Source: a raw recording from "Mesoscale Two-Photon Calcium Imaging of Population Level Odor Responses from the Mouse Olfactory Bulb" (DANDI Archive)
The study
The authors image the glomerular layer of both dorsal olfactory bulbs in awake, head-fixed mice on a running wheel, through a chronic cranial window, to ask how odours are represented across glomeruli during an odour and after it ends.

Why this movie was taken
It is one excerpt of many block-protocol trials, in which 5 s odours were given singly or in sequential pairs; it was not chosen for what it shows. Female Thy1-GCaMP6f mouse 148, session 3. GCaMP6f brightens as calcium rises. Acetophenone is on at 9.8-14.9 s and methyl salicylate at 15.9-20.9 s. Wheel speed is low at first and higher from about 39 s (unit not recorded). Top: fluorescence, fixed contrast. Bottom: dF/F against the mean before the first odour (dark grey no change, white rise, black fall; -23% to +77%). Three strips are stitched; black margins were not scanned. 5 µm pixels; 6 raw frames averaged per frame, about 0.38 s apart, for 59.7 s. Smoothed; no motion or bleaching correction, so tissue shifts can appear as changes.

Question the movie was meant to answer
Does glomerular-layer fluorescence change around either odour or afterwards, and if so where, when and in which direction?

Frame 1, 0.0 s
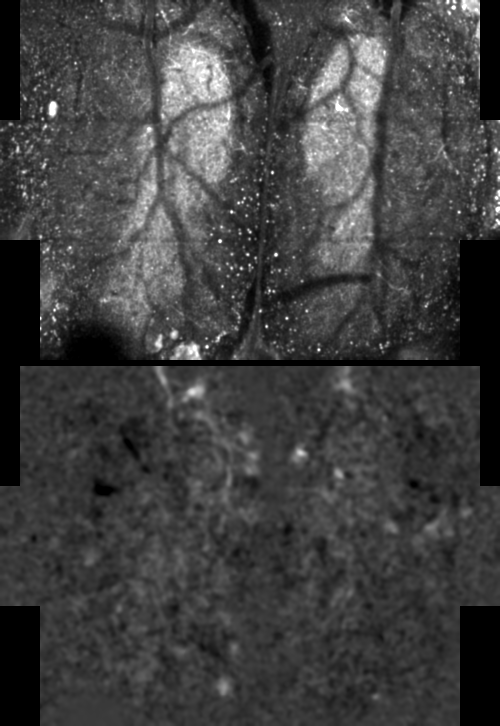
The two dorsal olfactory bulbs lie on either side of the midline, under dark, branching surface vessels that absorb light or carry no indicator. In Thy1-GCaMP6f mice, the sensor is known to be expressed mainly in mitral and tufted cells, whose apical dendrites receive input in the glomeruli. Sensory neurons sharing one odorant receptor converge on a few glomeruli per bulb, where they release glutamate onto these dendrites, while periglomerular and short-axon cells provide inhibition. A rise in GCaMP6f therefore mostly reports calcium entering excited output-neuron dendrites, and a fall suggests their ongoing activity has been suppressed. Acetophenone followed by methyl salicylate will test which glomeruli each odour recruits or suppresses, and whether the response outlasts the odour.

Before any odour, the bulbs are near their resting level. The bright neuropil beside the midline shows strong resting fluorescence, perhaps because the flat image plane cuts there into dendrites just below the glomeruli, so brightness there is not itself evidence of activity. The dF/F is mostly flat, with no large group of glomeruli clearly active. A few small rises near the midline could be spontaneous or breathing-driven activity. The tissue is steady, so the thin curved rises and thin dark streaks more likely show single processes above or below their own average, although a slight change of depth could mimic this.

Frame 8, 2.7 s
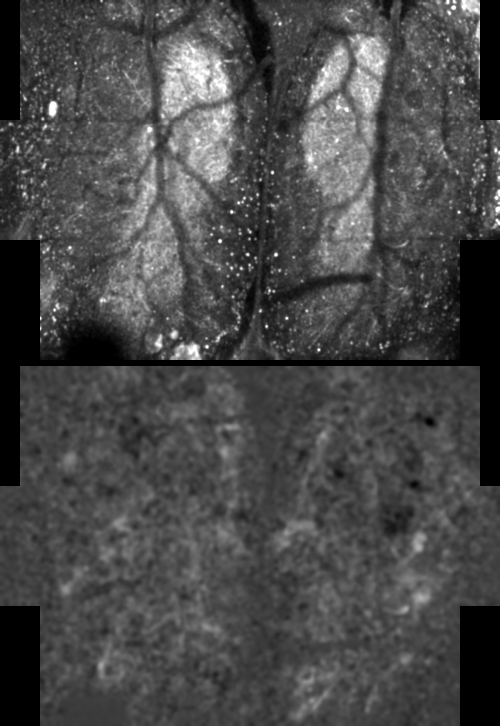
The bulbs are spontaneously active before any odour, in brief events scattered among different structures. In the left bulb, one thin, straight process lateral to the large vessel brightens by 1.5 s, peaks about 30% above baseline near 1.9 s and has largely faded by 2.7 s. Its neighbours stay steady and the tissue does not move, which favours a calcium transient in a single dendrite or axon. It lies where a dark streak appeared at 0.0 s, so that streak was probably this process between bursts, below a baseline that includes its active periods.

A compact patch of roughly glomerular size near the midline rises by 0.4 s, is brightest at 0.8 s and is gone by 1.1 s, perhaps one glomerulus bursting spontaneously. By 2.7 s, both bulbs show a weak, patchy rise of 6-8% while the midline changes less. Shared sniff-driven input could do this. More fine processes are also visible, but the bright puncta along the midline keep their brightness and position, so axial movement is the weaker explanation.

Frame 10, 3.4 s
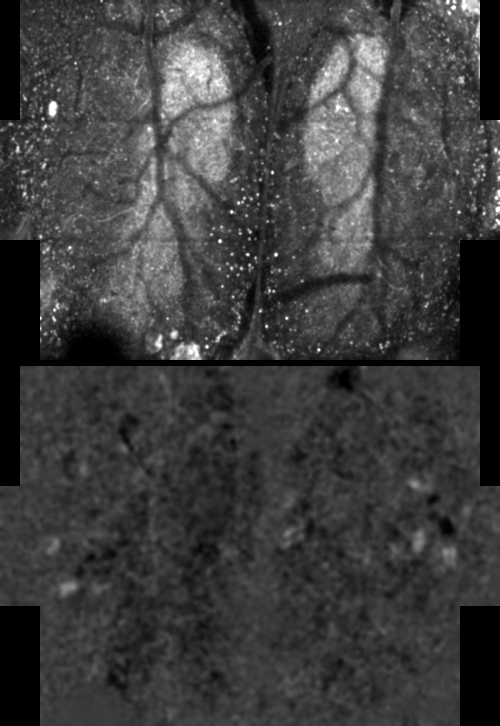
The bulbs lose their weak, shared elevation: it is still present at 3.1 s, then both fall about 3-5% below baseline by 3.4 s while the midline stays nearly flat. A brief drop in sniff-driven input to mitral and tufted dendrites could do this, and GCaMP6f decays fast enough. Fine processes in the posterior right bulb fade in the raw fluorescence, which leaves room for a small change of imaging depth, but the midline puncta are unchanged and the tissue does not move. One dip of this size is not enough to read as inhibition.

A few local signals depart from the shared trend. In the lateral right bulb, a compact, roughly glomerulus-sized spot stays elevated throughout, perhaps one spontaneously active glomerulus. A smaller patch on that bulb's medial edge also persists but shrinks. In the left bulb, a thin dark streak lateral to the large vessel returns at 3.1 s and remains. It is the earlier bursting process, now back below its own average, which fits a return to quiet.

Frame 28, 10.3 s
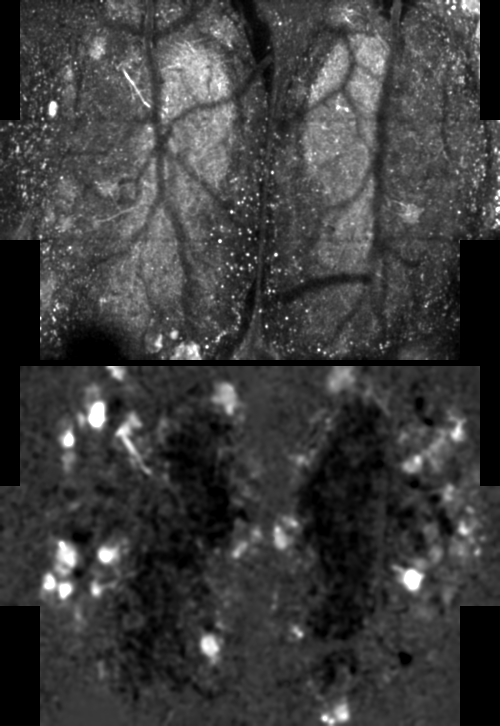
Acetophenone has recruited a sparse set of glomeruli in both bulbs. Before it, only scattered events occur, including a burst in a fine process of the posterior right bulb near 6.9 s, while the whole field drifts up and down by a few per cent. Several sites are already rising at 10.0 s, about 0.2 s after onset. By 10.3 s compact, roughly glomerulus-sized patches have brightened, the strongest to at least twice their baseline, most of them in the lateral left bulb, with others in the lateral and posterior right bulb and near the midline. This fits receptor-specific glutamate input driving mitral and tufted dendrites.

The bright medial neuropil falls in the same frame, by about 14% in both bulbs, roughly twice the largest pre-odour dip. The tissue is still and the midline puncta are unchanged, so movement is unlikely, and the drop is probably too fast for dilating vessels to absorb the light. It favours loss of ongoing activity, through periglomerular and short-axon cells, or granule cells if this plane includes deeper dendrites. Reduced sensory drive is an alternative: in other mice, suppressed output-cell signals were nearly always accompanied by reduced glutamate input (PMC8059884).

The left bulb's straight process was already bright at 9.2 s, as was a weak anterior right patch, so acetophenone did not start either signal. The process's return where the dark streak lay supports spontaneous bursting.

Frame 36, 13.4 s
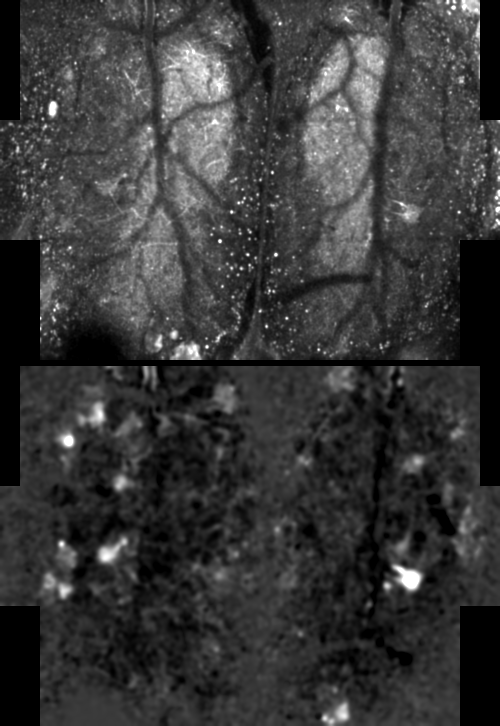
Acetophenone's response splits into sustained and declining glomeruli while the odour is still on. The lateral right glomerulus, the front lateral left one and the posterior right one stay strongly active at 13.4 s. Others fall well below their first peak, including the patches at the front of both bulbs and parts of the lateral left cluster. The posterior medial left glomerulus nearly fades at 11.5 s, returns at 11.9 s and is lost by 13.4 s. Receptor adaptation and feedback inhibition of sensory terminals could cause the decline, to different degrees in different glomeruli. In other awake mice, output-cell responses also weaken over successive sniffs (PMC3610170).

The suppression of the medial neuropil persists throughout, between about 8 and 16% below baseline. It is deepest from 10.7 to 11.9 s and again at 13.0 s, and shallower at 12.2-12.6 s and 13.4 s. Partly shared dips like these would fit sniff-driven input recruiting inhibition, but breathing was not shown. From 10.7 s some puncta and vessel edges change slightly, so a small depth shift may add to these later changes, and to a small left patch emerging from about 12.2 s.

The left straight process is quiet by 11.1 s despite continuing odour, again suggesting independent bursting.

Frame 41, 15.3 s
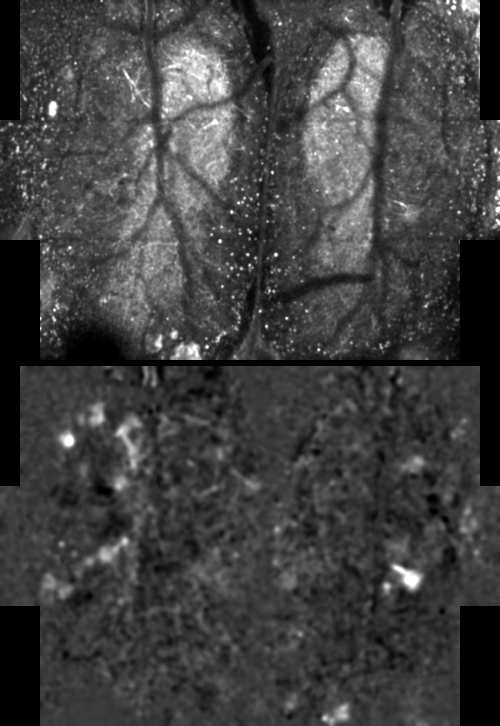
Acetophenone's response holds until the odour ends and then collapses. From 13.8 to 14.9 s most of the lateral left cluster and the lateral and posterior right glomeruli are strongly active, some recovering from a dip at 13.4 s. The front patches and the posterior medial left glomerulus regain only about a fifth to two fifths of their early height. The decline was therefore part brief dip, part lasting, with adaptation or inhibition probably differing between glomeruli. The medial neuropil stays about 8-13% below baseline to 14.9 s.

By 15.3 s, about 0.4 s after offset, most glomeruli have dimmed and the medial neuropil is back at baseline. The midline puncta do not change at this step, so falling receptor input, releasing output-neuron dendrites from suppression, fits better than a depth shift. The lateral right, posterior right and front lateral left glomeruli are still clearly active, although lingering odour or GCaMP6f's own decay could explain this.

The left straight process re-brightens from 13.8 s and stays bright past offset, out of step with the glomeruli. The tailed posterior right process behaves differently: it sits mostly 20-40% below its average through the odour and starts to lift at 15.3 s, as if suppressed along with the neuropil.

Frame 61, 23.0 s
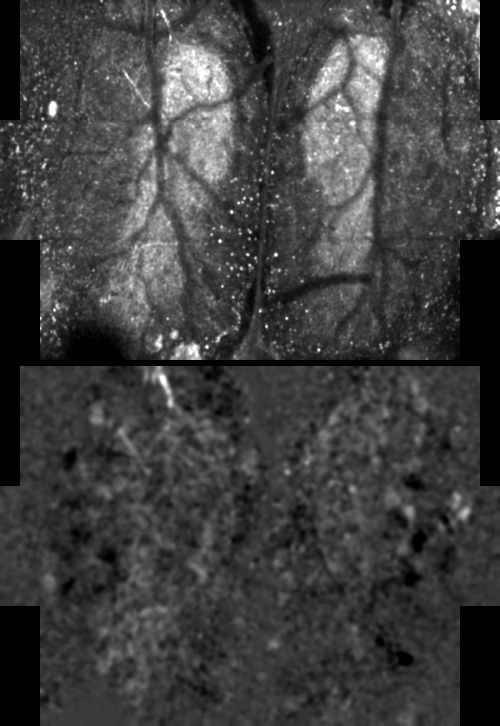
Both bulbs rebound briefly between the odours, then methyl salicylate engages a different, overlapping glomerular map. At 15.7-16.1 s the medial neuropil is about 5% above baseline, the lateral tissue rises too, and the tailed posterior right process bursts. This is no larger than some pre-odour swings, but its timing fits release from suppression, or the burst of sniffing seen at odour offset in other awake mice (PMC3610170).

From 16.1 s a posterior medial left glomerulus is strongly active again, one that acetophenone had driven only early. A posterior lateral right site and a weaker lateral left one, both slightly dark during acetophenone, now brighten, while acetophenone's lateral right glomerulus is silent. The front lateral left site dims in the gap and re-brightens, and the posterior right one stays bright, so both probably respond to both odours. These stimulus-bound glomeruli have mostly faded by 21.4 s, half a second after offset; the posterior lateral right site fades by about 22 s.

The medial neuropil falls again, but only by about 4% on average, a third of acetophenone's effect. Acetophenone's lateral right site and two lateral left ones stay about 20% below baseline, to 23.0 s at the lateral right; methyl salicylate may inhibit them, or acetophenone may have left them depressed.

A front left glomerulus driven by acetophenone, but silent during methyl salicylate, re-brightens by 25-35% at 21.4 s and is still bright at 23.0 s in steady tissue, a possible after-response. A front left process brightens from 20.3 s and outlasts the odour, while the posterior right process bursts again at 21.8 s, just after an odour ends.

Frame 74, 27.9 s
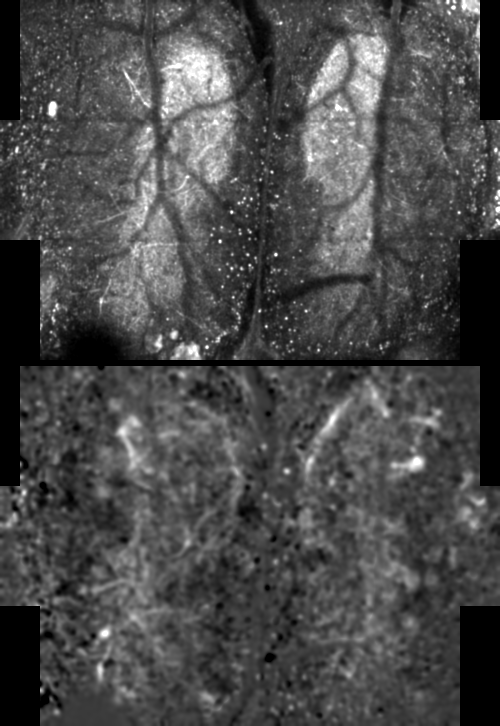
The bulbs settle toward rest after methyl salicylate, with scattered activity and one lasting glomerular signal, until the tissue moves at 27.6-27.9 s. The front left glomerulus that brightened after odour offset stays about 20-40% above baseline to 26.0 s and is at baseline by 26.4 s, about five seconds after the odour. It is a delayed response or a long spontaneous episode; one trial cannot say. The front left process fades by 25.3 s, while the straight left process is active at 24.1-26.0 s and quiet by 26.4 s. Two compact patches on the left bulb's medial side appear, one from 25.6 s and one from 26.4 s, and weaken by 27.2 s, probably spontaneous or sniff-driven.

The lateral dark patches lift at different times. Acetophenone's lateral right site is near baseline by 23.7 s, a lateral left one only after about 26.4 s, and others ease and return before then. Fading inhibition could do this, as could spontaneous activity returning to a level included in the baseline. The posterior right dark patch is the tailed process between bursts.

The lateral tissue begins to shift at 27.6 s. By 27.9 s, fine processes sharpen in both bulbs, the medial neuropil's borders brighten and many midline puncta turn dark. Such edge-following changes fit brain displacement and a new focal depth, and wheel speed rises slightly around then, so a body movement is likelier than a delayed odour response. Some compact lateral rises could still contain real calcium signals.

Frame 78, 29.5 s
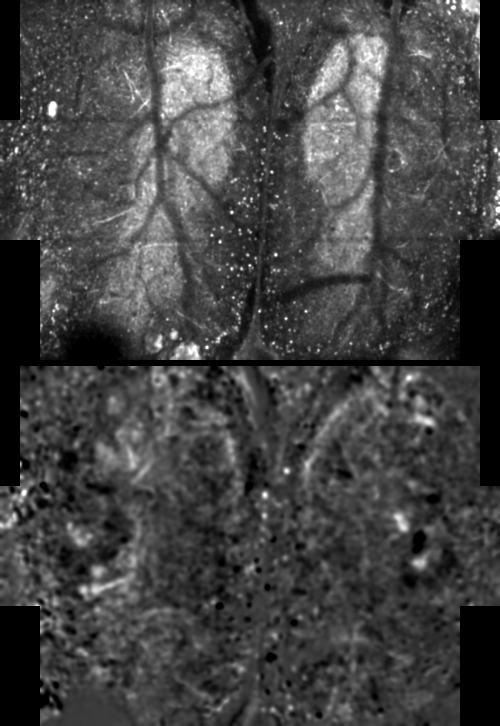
The bulbs stay displaced after the movement instead of springing back, so a lasting change in brain position or imaging depth now dominates. The sideways part is only about 2 µm, larger posteriorly, but this is enough to matter for fine dendrites. The medial neuropil keeps its bright borders and the midline puncta stay mismatched with baseline, while the neuropil's interior sinks from about 10% above baseline toward baseline. Wheel speed is slightly raised around this time but far from sustained running, so a brief step or postural shift is likely.

Different fine processes take turns. Two posterior lateral left spots are lost by 28.7 s, as an oblique process farther forward peaks and then weakens. A second process comes to cross the straight left one, which suggests that new dendrites are entering focus.

In the lateral right bulb, several compact patches strengthen together at 29.1 s, along with the tailed posterior right process, and some fade by 29.5 s as a neighbouring patch darkens deeply. Brief glomerular activation with local inhibition is possible, but a ring-like outline and branching processes also sharpen there, favouring refocusing. Over 8 s after methyl salicylate, this is weak evidence for a delayed odour response.

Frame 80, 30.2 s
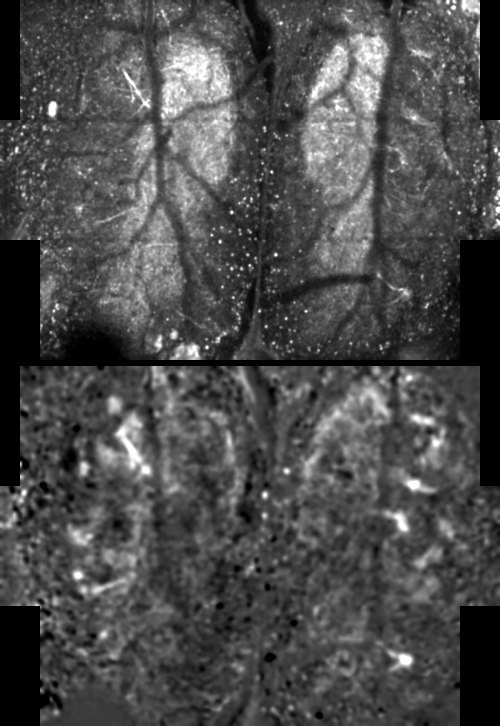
Output-neuron dendrites in both lateral bulbs become more active together, about 9 s after methyl salicylate ended. The left straight process beside the large vessel brightens by 29.9 s and further by 30.2 s. The tailed posterior right process, which dimmed at 29.5 s, rises again over the same frames to its strongest burst so far, and by 30.2 s a similar tailed structure lights up farther forward. These shapes could be apical dendrites joining their glomerular tufts. The midline puncta keep the same mismatch and the tissue hardly moves sideways, so further sideways movement is unlikely to explain this. A shared drive, such as a change in sniffing or arousal, is a plausible guess.

Depth still confuses the reading: the process crossing the left straight one disappears as more fine branches sharpen in the right bulb. Its deep dark patch is fading at 29.9 s and gone by 30.2 s, and a lateral rise there peaks at 29.9 s and weakens by 30.2 s, so neither suggests lasting inhibition or a sustained delayed odour response.

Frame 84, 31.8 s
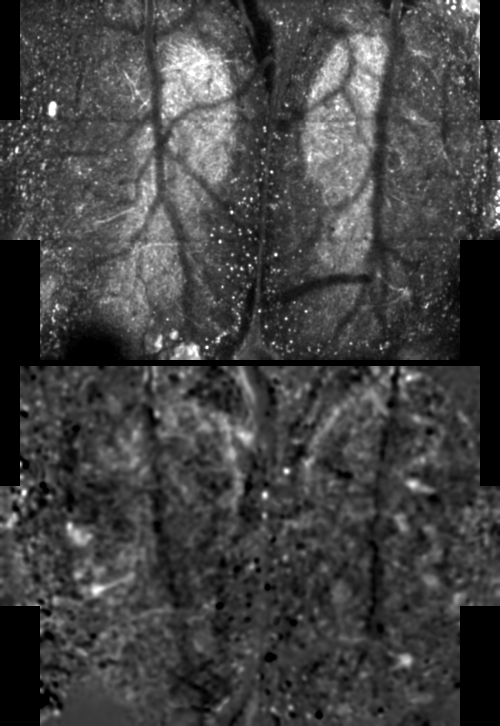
The joint activity in the lateral bulbs breaks up, and the two sides part ways. Most right-bulb structures are lost by 30.6 s, whereas the left straight process stays bright, weakens from 31.0 s and is nearly gone by 31.8 s. These different endings weaken my suggestion of one shared drive. The left process's gradual decline fits calcium clearing after a burst, but the right side's near-simultaneous loss, with some structures, including the posterior right process, weakly returning, looks more like a brief change of depth.

A lateral left compact patch brightens at 31.0 s, dims, then brightens again at 31.8 s; sniff-driven input could pulse a glomerulus this way, but two cycles are thin evidence.

The large vessels of both bulbs darken by 30.6 s and stay dark. Dilation, with more blood absorbing light, is possible, but the abrupt onset favours movement. By 31.8 s, fine fibres sharpen in the left medial neuropil, so tissue depth is still shifting.

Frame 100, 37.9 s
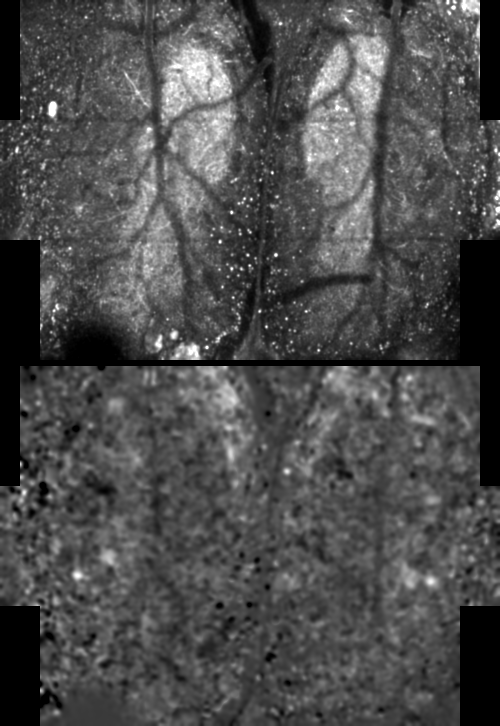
The lateral bulbs first flicker and quiet, then reactivate in brief, partly synchronised episodes, more than 15 s after methyl salicylate. The tailed posterior right process bursts at 32.2-32.5 s, with several lateral right patches at 32.5 s. The straight left process sits dark by 33.7 s, when much of the left bulb is slightly below baseline. One compact lateral patch in each bulb then brightens at 36.0 s, fades by 36.7 s and is bright again at 37.9 s, joined by neighbours. The right patch lies where acetophenone drove its strongest lateral glomerulus, but it reaches only about a quarter of that response. Shared sniff-driven input is plausible, but two episodes do not establish a rhythm or a delayed odour response. Just in front of the right patch, a dark one appears by 32.9 s, is absent at 36.0 s, returns at 36.7 s and lifts by 37.9 s. This alternation could reflect local inhibition, but refocusing would look similar.

At 37.5-37.9 s both bulbs and the midline brighten by roughly 5-11%, shortly before wheel speed rises. Arousal is a possible cause, although a rise that includes the midline is not specific to active dendrites. The left vessel's darkening has mostly gone by 32.9 s, while the right one's lasts until 36.7 s; movement remains likelier than dilation.

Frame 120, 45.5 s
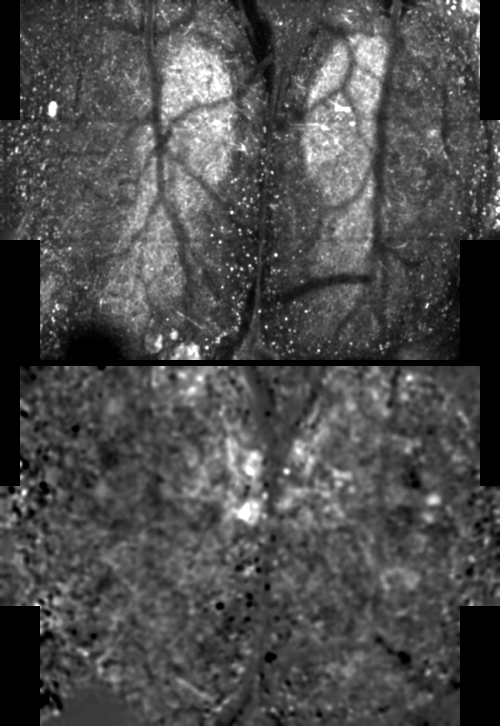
As the animal begins to run faster, the anterior medial neuropil of both bulbs brightens along its inner borders for several seconds, then eases by 44.4 s. This may include arousal- or sniff-related calcium, but sideways displacement should not brighten both borders alike. The borders' fixed, edge-following shape favours a depth change, and the rest of both bulbs and the midline rise with them around 39-42 s, while a light-dark line along the left vessel at 40.6 s shows added sideways movement.

Shorter events look more neuronal. The left straight process is bright again at 40.2-40.6 s. A compact lateral right patch flares at 44.0-44.4 s and fades, after which the site of acetophenone's strong lateral right glomerulus brightens from 44.8 s. By 45.5 s, two roughly glomerulus-sized patches beside the midline in the left bulb brighten strongly, with weaker clusters opposite. Shared sniff-driven input is plausible, but fine processes sharpen there too. Starting over 23 s after methyl salicylate, these are unlikely to be odour responses.

The posterior right process is weakly bright at 39.0 s but dark by 40.6 s, supporting silence between bursts rather than lasting inhibition.

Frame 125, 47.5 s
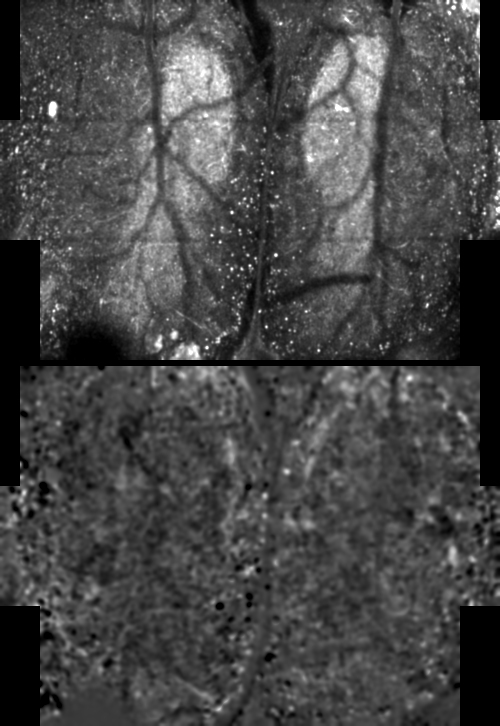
The burst beside the midline ends and activity passes briefly to other sites before both bulbs quiet. Of the left bulb's two medial patches, the anterior one is largely lost by 45.9 s, while the posterior one fades over about a second, a decline compatible with calcium clearing after a glomerular burst. A compact cluster in the lateral right bulb strengthens from 45.9 s, is strongest near 46.7 s and is gone by 47.5 s. It lies where acetophenone drove the strong lateral right glomerulus and reaches less than half of that response, so a glomerulus tuned to an earlier odour can also be active about 30 s later without it. These staggered times favour separate, local output-neuron activity over one shared sniff-driven volley.

A posterior lateral left process is bright at 45.9-46.3 s, weakens, returns at 47.1 s and then disappears. The straight left process's site turns dark from 47.1 s, again probably silent between bursts.

By 47.5 s much of both bulbs sits slightly below its recent level. Reduced shared drive is possible, but fine processes in the right medial neuropil also blur, so refocusing contributes. The inner borders remain weakly bright, consistent with persistent displacement.

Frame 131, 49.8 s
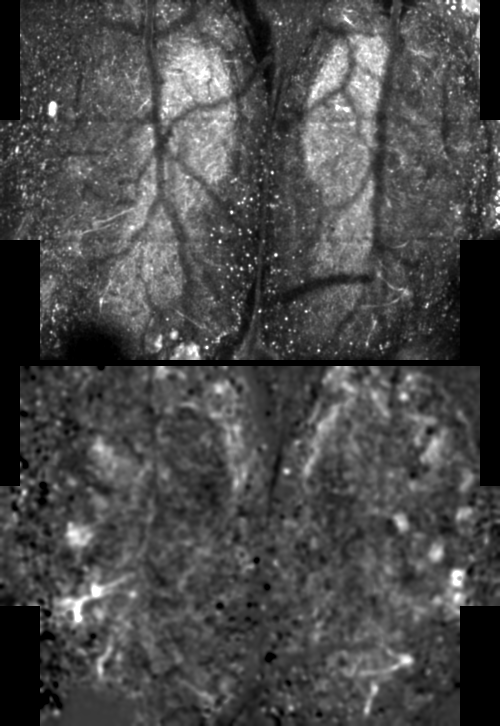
Output-neuron dendrites and several glomeruli in both lateral bulbs become strongly active together, ending the lull. Isolated events come first. Acetophenone's lateral right site flares at 47.8 s and fades, patches on both sides of the midline brighten at 47.8-48.2 s, and the tailed posterior right process bursts briefly at 48.2 s. A lateral left patch brightens at 47.8 s, is lost by 48.6 s and briefly returns at 49.0 s. From 49.4 s a compact patch and a branched process light up in the posterior lateral left bulb, as a row of compact patches and the tailed posterior right process brighten opposite; most strengthen by 49.8 s. Branches joined to brighter swellings could be apical dendrites and their tufts.

Shared drive from faster sniffing or arousal during running is plausible, but fine processes also sharpen in raw fluorescence and some midline puncta lose their mismatch, so refocusing contributes. The compact patches are the better evidence for calcium. The straight left process does not join in; its dark streak merely lifts. Over 28 s after methyl salicylate, this is unlikely to be an odour response.

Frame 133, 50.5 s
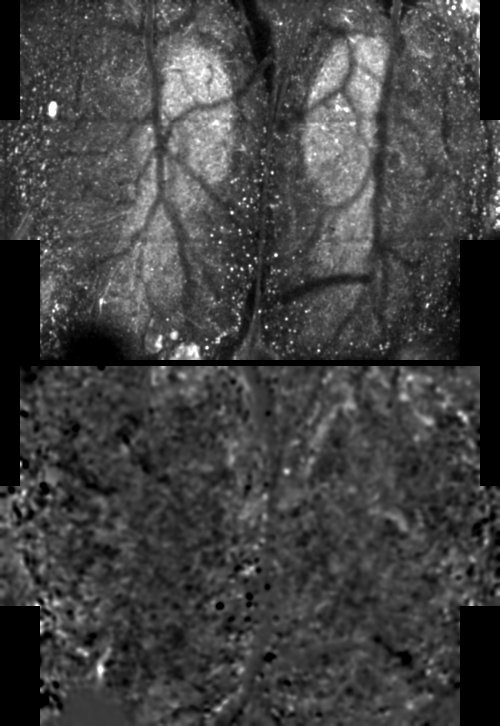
The joint episode in both lateral bulbs collapses almost as soon as it peaks. By 50.1 s nearly all the compact patches and the posterior right process are lost, whereas the branched process in the posterior lateral left bulb is still weakly bright, and gone by 50.5 s. GCaMP6f can decay this fast after a brief burst, and the branched process's stepwise fading fits calcium clearing. But so many sites dropping within one frame, as fine processes vanish from raw fluorescence and the midline puncta regain their mismatch, suggests the tissue also moved in depth. My reliance on the compact patches as evidence for calcium was therefore too confident.

A short curved structure beside the right medial neuropil brightens at 50.1 s and then weakens, probably entering focus briefly. A posterior left process stays bright throughout, so it is not tied to the shared episode. The posterior right process's site is dark by 50.5 s, as between its earlier bursts. The neuropil's inner borders also fade, most clearly on the left, consistent with a shifting imaging depth.

